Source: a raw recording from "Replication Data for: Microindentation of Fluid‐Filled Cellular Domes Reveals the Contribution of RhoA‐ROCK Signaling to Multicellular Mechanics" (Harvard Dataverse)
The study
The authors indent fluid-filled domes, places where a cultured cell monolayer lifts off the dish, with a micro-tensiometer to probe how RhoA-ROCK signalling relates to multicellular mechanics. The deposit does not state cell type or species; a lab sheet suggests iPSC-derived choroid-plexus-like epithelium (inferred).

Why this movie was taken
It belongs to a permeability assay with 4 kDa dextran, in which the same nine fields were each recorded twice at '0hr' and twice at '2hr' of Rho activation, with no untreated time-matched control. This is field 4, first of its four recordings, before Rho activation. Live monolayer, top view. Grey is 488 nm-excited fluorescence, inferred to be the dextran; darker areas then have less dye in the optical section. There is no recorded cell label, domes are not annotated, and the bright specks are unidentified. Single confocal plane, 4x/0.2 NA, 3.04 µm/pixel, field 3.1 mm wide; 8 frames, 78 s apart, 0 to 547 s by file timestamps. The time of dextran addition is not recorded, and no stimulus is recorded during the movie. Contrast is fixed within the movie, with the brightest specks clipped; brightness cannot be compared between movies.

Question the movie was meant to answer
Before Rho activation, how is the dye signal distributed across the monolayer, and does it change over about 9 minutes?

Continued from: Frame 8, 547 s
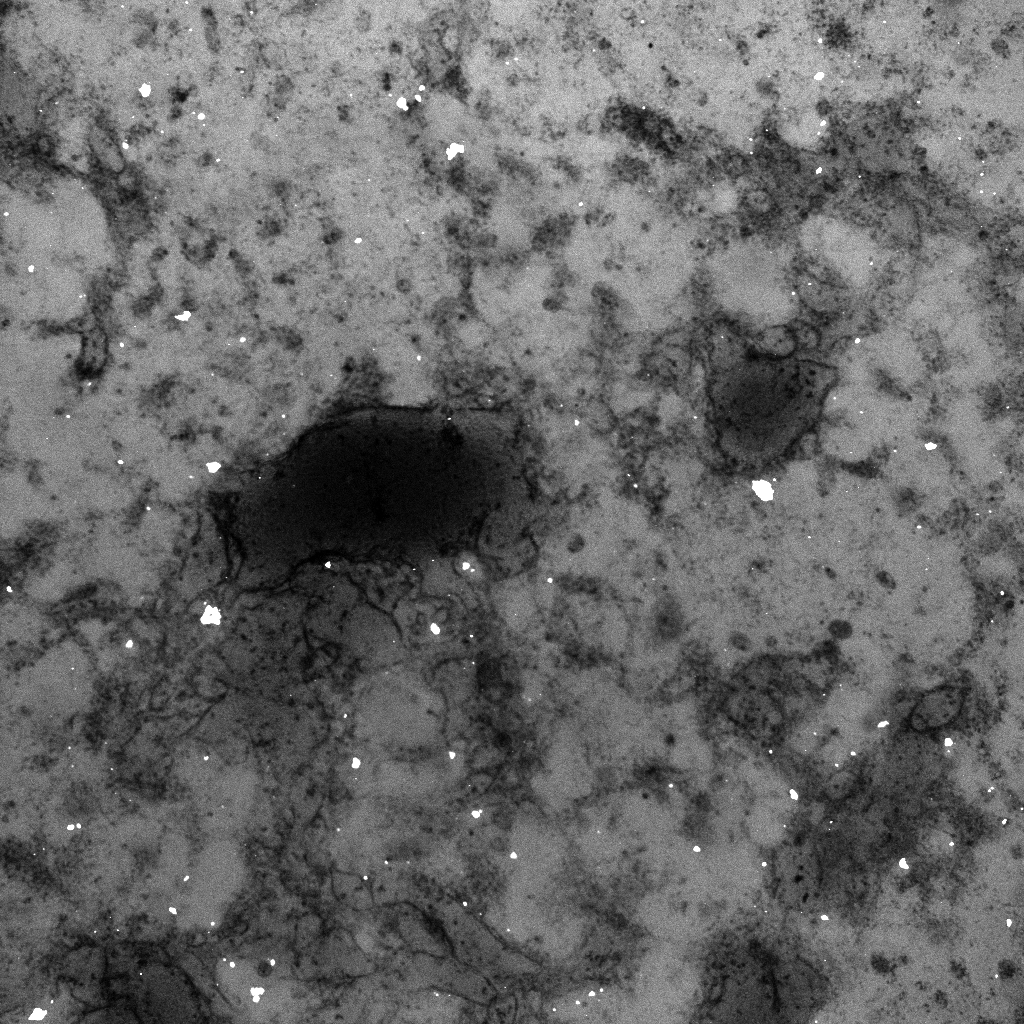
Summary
The epithelial sheet separates dyed medium from whatever lies beneath or within its raised regions. In dome-forming epithelia, cells pump fluid from their apical to their basal side [PMC10690596], and tight junctions keep that fluid in and tracers such as dextran out. Here one compartment nearly 1 mm long and another about 0.4 mm across were already dye-poor at 0 s. Both kept their outlines and dark cores through 547 s, as did the dim zones at the lower edge and the surrounding cell patches and strands. Free 4 kDa dextran should diffuse roughly 380 µm in that time, so open continuity with the dyed medium is unlikely. Sealed domes fit, but so does solid tissue. The tissue showed no visible contraction, collapse or migration. Only loose specks moved, probably debris or dye aggregates carried by medium. Their direction varied early; two distant large ones moved together at about 4 µm/s between 313 and 391 s, while others nearly stopped, and both had slowed by 547 s.

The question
Partly answered. The 0 s frame shows the distribution: dextran-attributed signal is patchy, fairly uniform over much of the field, reduced over mottled tissue, and lowest in the large compartment. From 0 to 547 s the pattern does not visibly change, and no dye front enters either compartment. The large one regained under 1% of its missing signal and the smaller about 2%; dim tissue in other baseline fields also brightened by up to about 1.6%, so this is not clear evidence of leak. The baseline is therefore uneven but nearly steady over nine minutes. The movie does not measure permeability: addition time is unknown, slow leak could go unseen, and an earlier leak could have levelled off. One thick optical section cannot separate dome fluid from solid tissue. Nor can this recording show any effect of Rho activation.

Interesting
The smaller compartment stays less dark than the large one. It may be lower, with more dyed medium in the section, or may have leaked earlier and levelled off. In a recording of this field begun about three hours later, under the Rho activator, both compartments are still dark and the smaller looks darker, which does not suggest progressive filling; changed gain and perhaps focus limit the comparison. A z-stack would give height; bleaching inside it and watching recovery, against a bleached solid region, would test exchange.

Dark branching strands gather around and below the large compartment. They could be folds or ridges left by an earlier, larger dome, or by tension at its edge. I am fairly sure they are tissue, since they stay fixed, but their history is a guess. In the later recording the strand-rich area is darker and merges with the compartment, perhaps because it has lifted, or because of focus. Membrane, actin and ZO-1 imaging in depth, with long recordings of domes forming and collapsing, would help.

If these are choroid plexus cells, the pumping direction is a puzzle. Their Na+/K+-ATPase is apical [PMC11048166], which suits secretion away from the dish if the apical side faces up. Staining for it in domes would show which way the cells face.

Speck speed and direction vary across the field and over time. Convection is likeliest; cilia are a weak possibility, since choroid plexus cilia are mostly non-motile [PMC4325912] and no beating is resolved. Bead tracking at several heights, repeated over fixed cells with temperature controlled, plus high-speed cilia imaging, would separate them.

